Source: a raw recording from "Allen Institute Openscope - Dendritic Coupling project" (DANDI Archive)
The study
The authors image two depths of visual cortex at once in awake, head-fixed mice, free to run on a wheel, to ask whether coupling between apical dendrites and cell bodies depends on how well visual input matches predictions. Mice are habituated to Gabor-patch sequences and natural movies, whose patterns are violated in later sessions.

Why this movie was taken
It is one of many sessions, not chosen for its content; no pattern violations here. Female mouse 655580 (Rbp4-Cre;Camk2a-tTA;Ai93, 107 days old), primary visual cortex. Layer 5 pyramidal neurons express GCaMP6f (brighter when calcium rises with activity). Left: nominal depth 19 µm, aimed at apical dendrites. Right: 351 µm, aimed at cell bodies. A bright cell can ghost at the same spot in the other panel (crosstalk). Blank screen 0 to 9.9 s, then Gabor sequences to 50.1 s (four 0.3 s images, 0.3 s blank, every 1.5 s). Mean running speed per 2.5 s ranges from 10 to 53 cm/s. Two-photon at 9.5 Hz, motion-corrected and denoised by the authors, three frames averaged (about 0.3 s per frame), so single images are barely resolved. Contrast is fixed, set separately per panel; scale not recorded.

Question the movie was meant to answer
How does activity in the dendritic and somatic planes behave, and relate, during a blank screen and regular Gabor sequences?

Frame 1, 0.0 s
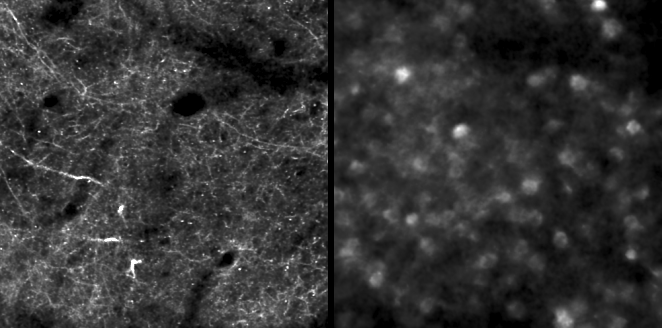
Layer 5 pyramidal neurons of primary visual cortex are being watched at both ends. Each cell body sends an apical dendrite toward the pia, where it branches into a tuft. In other work, the tuft receives much of the feedback and modulatory input, while the basal and perisomatic dendrites get more of the feedforward visual drive. Back-propagating spikes and dendritic calcium spikes can link the two compartments, and the experiment asks how tightly they do so, first without patterned input and then during familiar Gabor sequences.

The mouse is now facing a blank screen, so any activity is spontaneous or related to running and arousal. In the superficial plane, thin tuft branches and puncta form a dense mesh around unlabelled gaps, probably blood vessels. A few short segments are far brighter, which could mean high calcium, strong expression or a lasting bright deposit; one frame cannot separate these. In the deep plane, most somata are dim, some with darker centres as expected when GCaMP6f stays out of the nucleus, and only a handful are bright. This suggests sparse activity, though resting brightness also varies with expression. No tuft branch can be assigned to a soma from this view.

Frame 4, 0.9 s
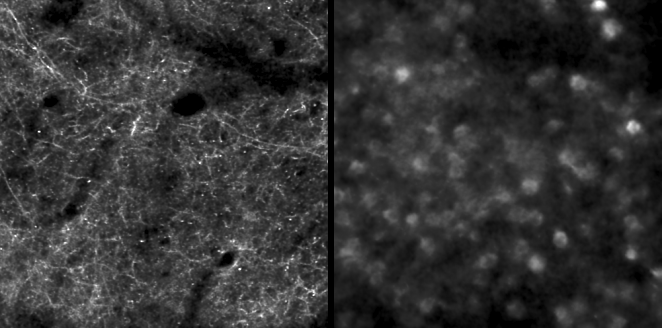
Calcium is falling in one set of tuft branches while other branches and somata take their turn, so even without patterned input layer 5 activity is sparse and brief. The four very bright tuft segments seen at the start dim together, clearly by 0.3 s, and are close to the surrounding mesh by 0.6 s, with faint outlines left in place. This rules out my lasting deposit or strong expression; it was a calcium transient, with a decay plausible for GCaMP6f. Their shared timing suggests branches of one tuft crossing the thin imaging plane, probably after a dendritic calcium spike or back-propagating burst, though co-active cells would look similar.

A different branch cluster brightens by 0.3 s, peaks near 0.6 s and fades, and another segment appears at 0.9 s. Below, several somata dim as a few others brighten at 0.6 to 0.9 s. Both compartments are active in the same second, but that overlap alone does not show coupling.

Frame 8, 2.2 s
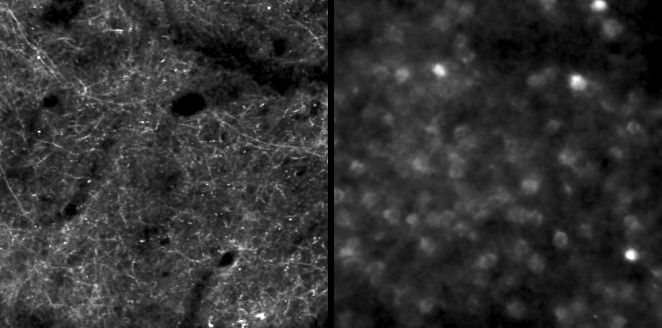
Three layer 5 somata now raise their calcium one after another, so spontaneous activity is still being carried by different cells in turn rather than by the whole population. One near the deep plane's side edge is clearly brighter by 1.6 s. A second appears at 1.6 s and keeps climbing through 2.2 s, and a third, already moderately bright, jumps only at 2.2 s. GCaMP6f usually reports a single spike with a faster rise, so the second cell's climb over about 0.6 s probably reflects continued firing. Meanwhile several somata active at 0.9 s dim, and most others barely change, which argues against a uniform arousal signal.

In the tuft plane, the segment active at 0.9 s is quiet by 1.3 s. A new cluster lights up at 1.9 s and strengthens, and another short branch follows at 2.2 s. No matching bright spots appear in the deep plane, so the cluster is not a crosstalk ghost. Its onset follows the first somatic rises, but neither plane shows which tuft belongs to which soma.

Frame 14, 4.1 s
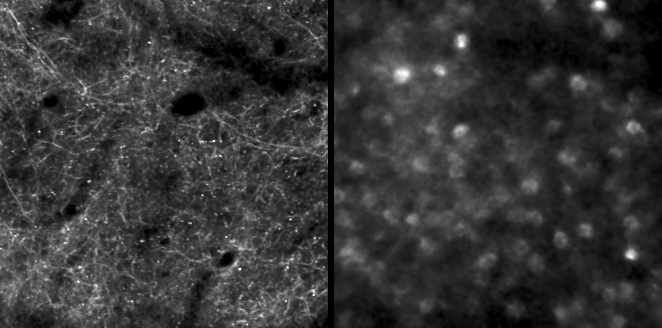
Layer 5 activity ebbs for about a second, then a fresh group of cells fires, still without patterned input. Two of the recently active somata lose calcium through 2.8 to 3.2 s, as does the tuft cluster that lit up around 2 s, so those bouts have probably ended. One of the two somata then rises again at 3.5 s and is fading by 4.1 s, suggesting a second burst. A neighbour jumps at 3.8 s, and two more nearby jump at 4.1 s, while two somata elsewhere rise more modestly. This bunching could reflect shared input or an arousal change during running, but most cells stay unchanged, so it is at most a small subset. The side-edge soma loses only about 40% of its signal in these two seconds, too slow for one transient, so it probably keeps firing at a falling rate.

In the tuft plane, a short row of puncta beside the central vessel lights up at 3.5 s and is weakening by 4.1 s, probably one branch weaving through the thin plane. It coincides with the reactivated soma and precedes the later ones, but a single coincidence cannot establish a link.

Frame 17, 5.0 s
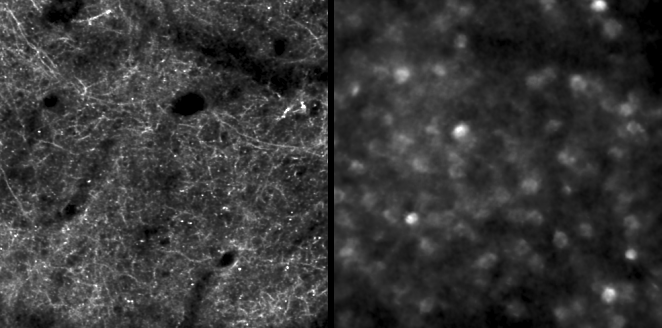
The upper group of layer 5 somata falls quiet while other cells and two tuft branches take over, so spontaneous activity keeps moving through small subsets. All three somata in that group lose calcium from 4.4 s, and the side-edge soma dims too, suggesting its sustained firing is easing. One soma jumps at 4.4 s and peaks near 4.7 s; another climbs through 5.0 s, and a third rises sharply at 5.0 s.

In the tuft plane, the row of puncta is gone by 4.7 s. A thicker fork near the side edge ignites at 4.4 s and stays bright through 5.0 s. It is the same fork that flared at 0.6 s, so this dendrite has been recruited twice within about four seconds; the longer bout could reflect a dendritic calcium spike or repeated bursts. A separate branch lights up at 5.0 s. A soma next to the fork flares at 4.4 s and fades as the fork peaks. A rounded spot beneath the fork appears only at 5.0 s, so crosstalk must be considered, but its later onset fits a simple ghost poorly. Neither can yet be assigned the tuft.

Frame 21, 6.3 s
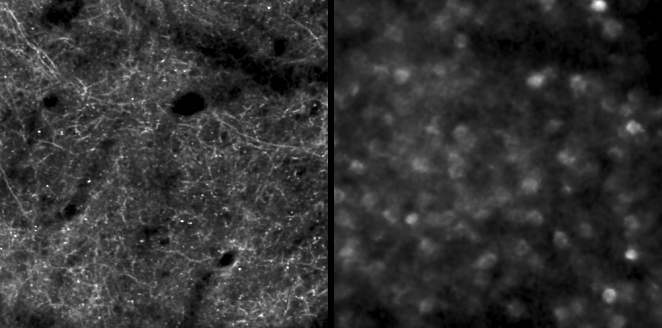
Layer 5 activity spreads for about half a second through several tuft branches, then collapses, while somatic calcium decays more slowly. The side-edge fork has lost over a third of its signal by 5.4 s and nears the mesh by 6.0 s, but the other branch stays bright as segments near it join in. By 5.7 s, scattered pieces brighten further into the plane, and more, including long parallel processes, are lit at 6.0 s. Almost all are quiet at 6.3 s. The staggered onsets suggest several tufts rather than one.

In the deep plane, one soma jumps at 5.4 s and decays slowly; another starts then, peaks around 5.7 to 6.0 s and is still elevated at 6.3 s. The soma that rose sharply at 5.0 s dips, then flares again at 6.0 s, so it probably fires a second burst. Faster calcium clearance in thin dendrites could explain the mismatch between planes; other layer 5 work also found slower kinetics in the soma [PMC6974354]. Different cells being sampled could do the same.

The rounded soma beneath the fork peaks at 5.4 s, as the fork is already falling, so it is probably a real soma rather than crosstalk. Its delay does not prove that it owns that tuft.

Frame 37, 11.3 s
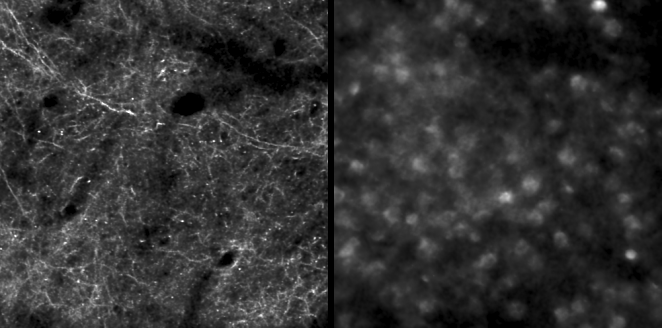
Layer 5 moves from a mostly quiet tuft plane to a modest dendritic event shortly after the Gabor sequences begin at 9.9 s, but without an obvious population-wide visual response. During the remaining blank period, several recently active somata lose calcium by 7.3 s, and another soma flares alone at 8.5 s. The side-edge soma, bright earlier from 1.6 to 5 s, flares again by 6.6 s and then declines over about four seconds. That is slow for one GCaMP6f transient, so a strong burst with tapering firing is likely. No tuft branch shows a matching prolonged signal; its tuft may lie outside the thin plane, or its spikes may invade it poorly.

At 10.4 s, early in the first sequence, the tuft plane still looks much as before. By 11.3 s a long process and separate branches near the central vessel are bright; they hold at 11.7 s. One central soma has crept up slightly by 9.8 s but rises mainly between 10.4 and 11.3 s, within the first sequence. Vision could therefore have driven both, but one occurrence during running cannot exclude spontaneous activity.

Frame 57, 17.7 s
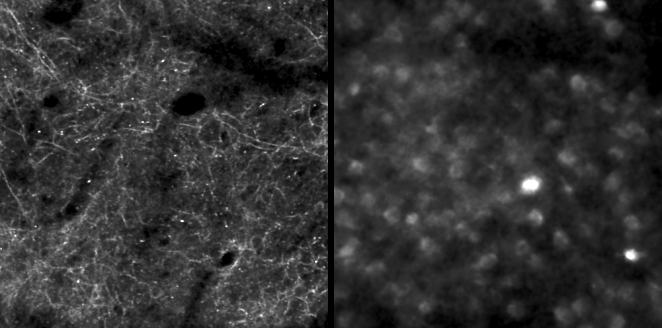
Layer 5 produces two more tuft events while a few somata take up long bouts of firing, and most of the population stays near its resting calcium. The tuft event at 11.3 s is over by 12.3 s, and the central soma that rose with it has faded too.

The soma near the deep plane's side edge flares again by 13.6 s, decays through 16.7 s and is bright once more at 17.7 s. It has therefore burst in both blank and Gabor periods and does not flare with every 1.5 s sequence, so running, arousal or internal drive is at least as plausible as vision. A small soma rises at 15.1 s, and the large soma above it jumps at 16.4 s and again at 17.3 s, becoming very bright by 17.7 s, probably as spikes add calcium faster than it clears.

At 16.1 to 16.4 s a spray of short branches around the lower vessel lights up together, as sections of one tuft crossing the thin plane would. It ignites just before the large soma jumps. At 17.0 to 17.3 s different branches, near the side and lower edges, accompany the soma's second jump. Since the two events share no visible branches, they cannot both be read simply as this soma's tuft.

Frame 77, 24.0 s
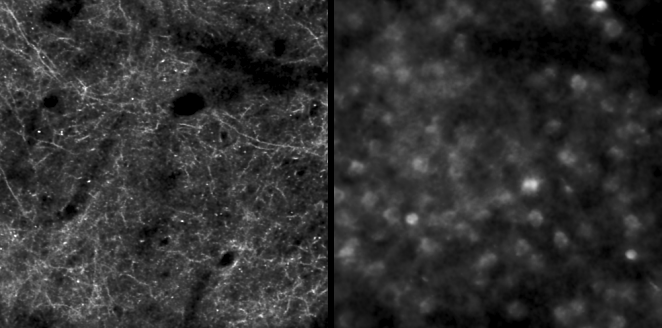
Two layer 5 somata dominate the deep plane with long bouts of firing, while three separate tuft events flash by and the rest of the population shows no shared response to the Gabors. The large soma loses calcium by 18.6 s, climbs from 19.5 s, peaks from 20.2 to 21.1 s and then declines, so it probably fires a second burst. It is dim again by 24.0 s and does not follow every sequence. The soma near the side edge stays very bright through 20.8 s and fades by 24.0 s; GCaMP6f decay alone would not hold it up that long, so firing probably continues across sequences.

In the tuft plane, long processes brighten at 19.2 to 19.5 s as the small soma beside the large one jumps. A branched tree near the other side edge is intense at 20.2 to 20.5 s, late in a sequence, and dark by 20.8 s. Two branches near the lower corner follow at 21.1 to 21.4 s. During the tree's event the large soma is climbing, but a faint diffuse patch also brightens low in the deep plane, perhaps an out-of-focus cell body. Each event lasts about 0.6 s, whereas the two dominant somata stay up for seconds.

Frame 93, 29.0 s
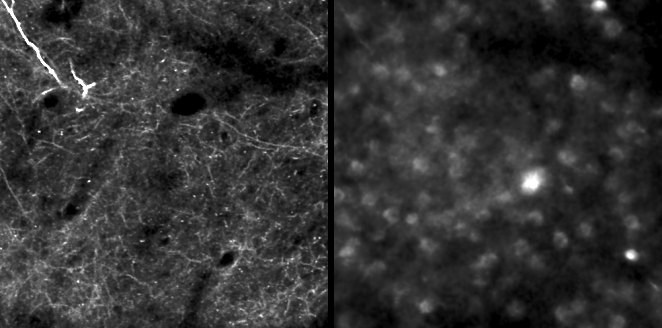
Layer 5 tufts produce two strong, brief calcium events, each alongside rising activity in a few deep cells. At 25.5 s several widely separated tuft branches, some faintly lit by 25.2 s, become intense together and hold to 26.2 s; by 26.5 s only faint traces remain. As they ignite one soma flares, the large soma strengthens, and a tapering deep process, probably a dendrite, brightens. The soma near the side edge jumps at 25.8 s and stays bright through 28.1 s, probably through continued firing. The scattered branches could be one broad tuft or several tufts driven together.

A different set, a long, thick process and forked segments, begins to glow at 28.4 s, is intense by 28.7 s and peaks at 29.0 s. The signal at the large soma's site grows and shifts sideways by about half a soma width. A second source overlapping the large soma, probably a neighbouring cell body, has therefore joined in, and it is a better candidate partner than the large soma itself. The two tuft events begin 0.3 to 0.6 s into their sequences, but most somata stay unchanged, so neither suggests a population-wide response to the Gabors.

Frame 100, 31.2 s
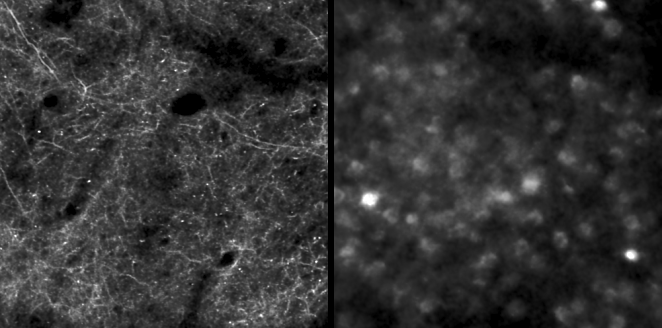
The tuft event ends while its somatic counterpart lingers, and layer 5 activity then passes to other cells. The thick process and forked segments stay bright at 29.3 s but drop almost to the surrounding mesh by 29.6 s, leaving faint thin processes. The source overlapping the large soma is strongest at 29.0 to 29.3 s, still elevated at 29.6 s and declines to 31.2 s. If it owns the branches, faster clearance in thin dendrites or continued somatic firing could explain the lag; two co-active cells remain possible.

A soma near the opposite side of the deep plane, dim at 30.6 s, lights up at 30.9 s and brightens further by 31.2 s, as expected for a burst. The soma near the side edge roughly doubles its signal at 30.9 s, and the small soma beside the large one rises at 31.2 s. These rises fall around the sequence onset at 30.9 s, so a visual trigger is possible, but the first soma and the small one did not visibly respond after the onset at 29.4 s. No clear tuft event accompanies them, and most somata stay unchanged.

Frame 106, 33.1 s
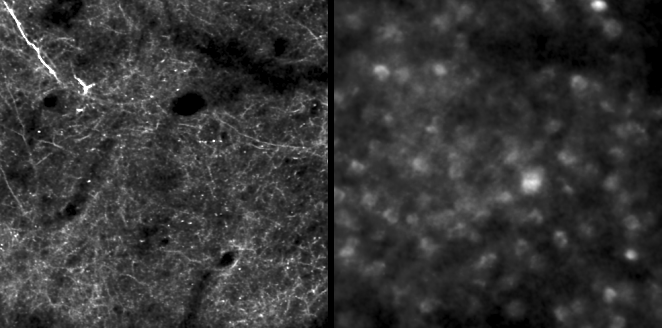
Layer 5 produces another strong tuft event, and the source overlapping the large soma fires with it, while other cells take short turns. The soma that lit up at 30.9 s loses most of its signal by 31.8 s, so its burst has probably ended. The small soma beside the large one fades after about 32.2 s, and an upper soma peaks near 32.5 s.

In the tuft plane, a long process and a nearby fork begin to brighten at 32.8 s and become intense by 33.1 s, with a row of puncta near the central vessel. The deep source holds steady until 32.8 s, then jumps at 33.1 s at the same offset position as at 29.0 s. Thin dendrites can show calcium sooner than a soma, so this 0.3 s lead does not prove a dendritic origin. The branches are those active at 29.0 s, so the same dendrite and the same deep source have now fired together twice, which strengthens the case for one cell, though shared input remains possible. The dendrite starts about 0.4 s into its sequence, close to the 0.5 s of its earlier event. Two events cannot establish visual locking, but they no longer argue against it.

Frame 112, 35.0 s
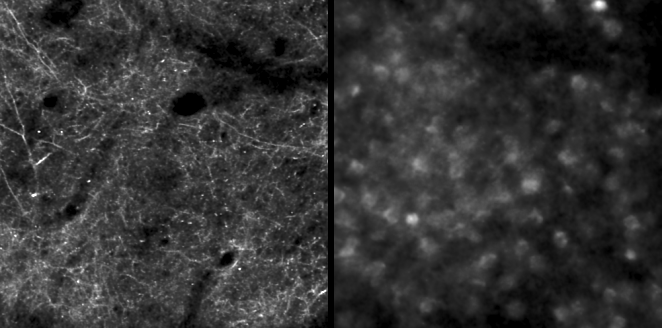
Layer 5 closes the paired dendritic and somatic event on different clocks, then passes activity to other small groups. The long process and fork weaken by 33.4 s and are back near the mesh by 33.7 s, while the deep source is at its brightest around 33.4 s, halves by 33.7 s and tails off through 35.0 s. A similar lag followed the 29.0 s event, as expected if thin dendrites clear calcium faster or the soma keeps firing. A neighbouring soma jumps at 33.4 s as an upper one peaks, so several cells are active around the tuft event and the offset source is not its only possible owner.

A different tuft cluster, beside the lower vessel, lights up at 33.7 s, holds at 34.0 s and is gone by 34.4 s, without a clear new somatic partner. At 35.0 s other branches ignite as a small, distant soma jumps after a slight earlier rise. The 33.7 s onset falls in the blank before a sequence and the 35.0 s one near a sequence's end, so these tufts share no common response to sequence onset, though each could still prefer a particular image.

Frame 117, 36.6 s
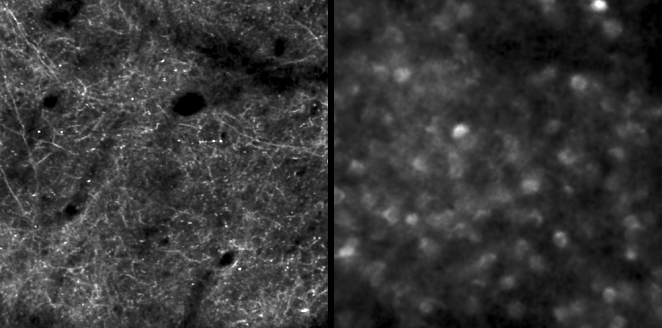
A strong calcium event sweeps through one branched layer 5 dendrite and then shuts off quickly, while somatic activity passes between cells more slowly. The branch that began to glow at 35.0 s becomes intense along its whole visible tree by 35.3 s, holds at 35.6 s and is nearly back to the mesh by 35.9 s. That all its connected limbs light up suggests a regenerative dendritic spike or a back-propagating burst. It is the same tree that fired at 20.2 s, and both events peak in the blank at a sequence's end.

An upper soma jumps at 35.3 s and peaks at 35.6 s, but it was silent at 20.2 s, and the large soma that was climbing then is quiet now. So neither is a steady partner. The faint diffuse patch low in the deep plane brightens both times, so an out-of-focus cell body there is the more consistent candidate. The small soma that rose at 35.0 s is still bright, and another peaks at 35.9 s. A row of puncta near the central vessel then brightens at 36.3 to 36.6 s as a central soma climbs in step. Shared ownership is unproven.

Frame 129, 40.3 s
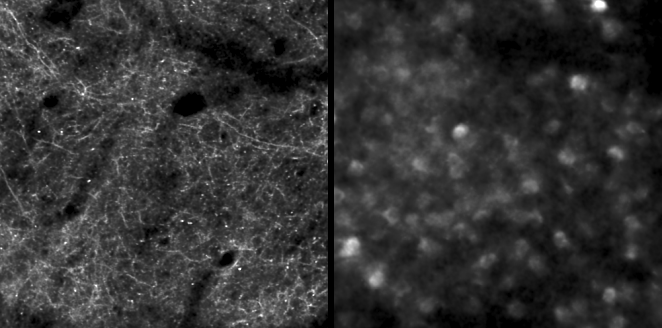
Layer 5 tufts fire in quick succession, and one branch and one deep soma fire together twice. At 37.2 to 37.5 s many separate branches, near the upper side edge and around the lower vessel, light up in one of the widest tuft events so far. At 37.8 to 38.1 s another scattered set follows, including a fork near the lower edge. The fork is strongest at 38.1 s, dark by 39.1 s, intense at 39.7 s and dark at 40.3 s. A nearby soma peaks at 38.1 and 39.7 s but stays visible between bouts, as slower somatic clearance would allow. The two sites lie more than a soma's width apart, so a ghost at the same spot cannot explain the match.

Two neighbouring somata near the opposite side edge are bright at 37.2 and 40.3 s. One of them also rises at 38.8 s, so it brightens 0.3 to 0.4 s into three successive sequences, and the central soma climbs at the same three moments. That is the clearest hint of a visual response, although running or a shared internal rhythm could also pace them. Meanwhile an upper soma jumps at 38.5 s and stays elevated, probably through continued firing.

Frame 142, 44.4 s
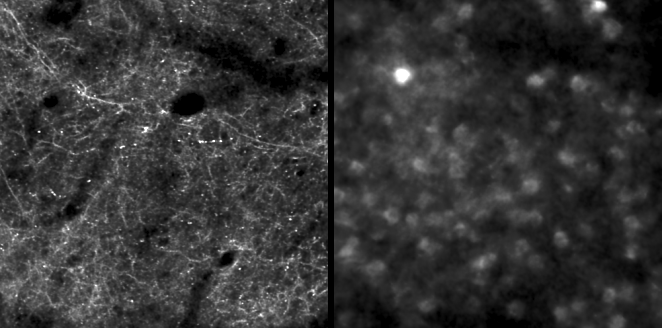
Layer 5 fires two brief tuft events separated by about three quieter seconds, and the second coincides with one of the strongest somatic flares so far. At 41.0 s two curved processes near the tuft plane's lower edge and puncta below the central vessel are bright; all are near the mesh by 41.6 s. An upper soma flares and fades with them, making it a candidate partner, though a small lower soma is also bright. The paired somata by the side edge lose calcium, but one rises again at 43.2 s. The central soma jumps at 41.9 s, briefly joined by another cell. Both rises come 0.3 to 0.5 s into a sequence, where these two cells also rose before.

A soma near background at 43.8 s is already bright at 44.1 s and intense at 44.4 s, probably from a burst. A branching tuft process and puncta near the central vessel are strongly lit at 44.4 s and peak at 44.8 s. A second soma rises at 44.1 s too, so ownership stays open. The flare starts about 1.2 s into its sequence, as the last image gives way to blank, so a response to the fourth image is possible. One soma at the upper border is equally bright all along, better explained by strong expression than by firing.

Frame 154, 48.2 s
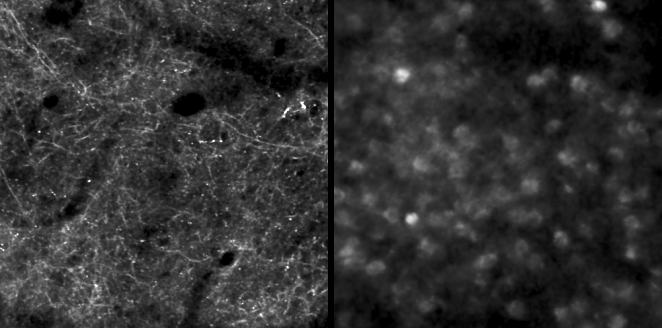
Layer 5 somata and tufts repeat their calcium events here, but mostly with changing partners. The soma that flared at 44.4 s dims by 45.1 s, rises a little at 45.7 s and flares again at 47.3 to 47.6 s. Its earlier partner, the branching tuft process, is quiet by about 46 s and does not reignite; separate short segments light up instead and are gone by 48.2 s. That weakens the case that this soma owns the process, unless its spikes invade the tuft unreliably. Its three rises start 1.2 to 1.4 s into three successive sequences, late enough to follow the last image, so a weak visual lock is possible. Six other somata jump with it at 47.3 s, which makes shared input likely.

The side-edge fork that fired at 0.6 and 4.4 to 5.4 s returns. It lights up by 44.8 s, peaks at 45.4 s, fades by 46.6 s and reignites at 47.9 s. The rounded soma beneath it rises moderately at 45.4 s and again at 47.3 s, before the fork returns. A nearby soma peaks near 46 s but stays dim at 48.2 s, when a small distant soma jumps, so neither of these is a consistent partner.

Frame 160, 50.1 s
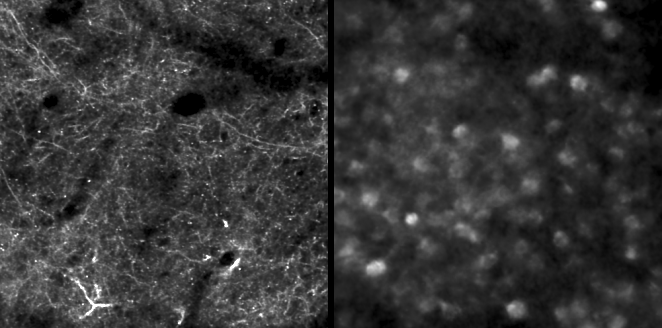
Layer 5 falls quiet for about half a second, then several cells switch on almost together, the broadest somatic rise so far by a small margin over 47.3 s. A Y-shaped tuft branch near the lower edge and segments around the lower vessel, all quiet at 49.5 s, ignite at 49.8 s and strengthen by 50.1 s. One central soma is already rising at 49.8 s, and about eight scattered somata jump at 50.1 s. Shared input from vision, running or arousal could recruit such a group, and tuft calcium appearing first need not mean dendritic initiation. The rises come 0.9 to 1.2 s into the sequence. Several of these somata also jumped late in the sequence at 47.3 s, which hints at a common drive but does not separate vision from an internal rhythm.

Earlier, the rounded soma almost beneath the side-edge fork lights up at 48.5 s, and both fade by 49.5 s. It follows the fork by 0.3 to 0.6 s, as it did at 5.0 s, so this is one of the better candidate pairs. The delay fits simple crosstalk poorly, though overlap keeps it possible. The upper soma from 47.3 s declines slowly.

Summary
Layer 5 pyramidal neurons join two input zones: a soma collecting mainly local and feedforward drive, and an apical tuft receiving much feedback. Spikes travelling up the apical dendrite and dendritic calcium spikes can link them. GCaMP6f shows sparse activity at both ends, carried by changing small subsets. During the blank screen (0 to 9.9 s), tuft branches mostly flashed for a second or less, as at 0.0, 0.6 and 2.2 s, with a broader spread from 4.4 to 6.0 s. Somata fired in turn, some staying bright for seconds.

The Gabors brought no obvious population-wide response. Two somata dominated from 16.4 to 24.0 s while brief tuft events continued at 16.1, 17.0, 19.2, 20.2 and 21.1 s. Strong tuft events followed at 25.5, 28.7, 33.1, 35.3, 37.5 and 38.1 s, and others at 39.7, 41.0, 44.8 and 47.6 s. At 47.3 and 50.1 s about seven or eight somata jumped together.

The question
The movie answers this partly. Tuft events are sparse, brief (usually about 0.6 s) and often fill connected branches; somatic transients are somewhat longer (median about 0.9 s), with a few lasting for seconds. Activity in neither plane rises on average at any one point of the sequence. After 35 s, however, some somata repeat at similar points in successive sequences (37.2, 38.8 and 40.3 s; 44.1, 45.7 and 47.3 s), so weak, cell-specific locking is possible.

The planes do go together as populations: new tuft activity and somatic rises coincide (correlation about 0.4 at zero lag, against about 0.08 scatter for shifted data), similarly in the blank and during Gabors. Shared drive could produce this as well as coupling within cells. Almost any moment has some soma rising, so single coincidences mean little. Other work found that nearly all tuft events reach the soma, while about 40% of somatic events fade on the way up, whatever the visual input or running [PMC6974354]. This movie cannot test that per cell, since no branch is traced to a soma.

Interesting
Repeats are the best guide to ownership. One long process fired at 28.7 and 33.1 s, each time with a deep source overlapping the large soma but offset by half a soma width. The large soma itself flared with different tuft sets at 16.4, 17.3, 20.2 and 25.5 s, so it cannot own them all. Confidence is moderate that the offset source is a separate cell; a z-stack tracing its dendrite would test it.

A branched tree fired at 20.2 and 35.3 s with different sharp somata, but both times a diffuse deep patch brightened. Its cell body may lie just out of focus, which would hide true coupling in two-plane data. This is a guess; imaging several deep planes would show it.

A fork at the side edge fired in four bouts (0.6, 4.7, 45.4 and 48.5 s), and a rounded soma beneath it followed by 0.3 to 0.6 s in the second and last. Overlap leaves some crosstalk possible. Longer recordings compared with time-shuffled data would tell whether it is a reliable pair.

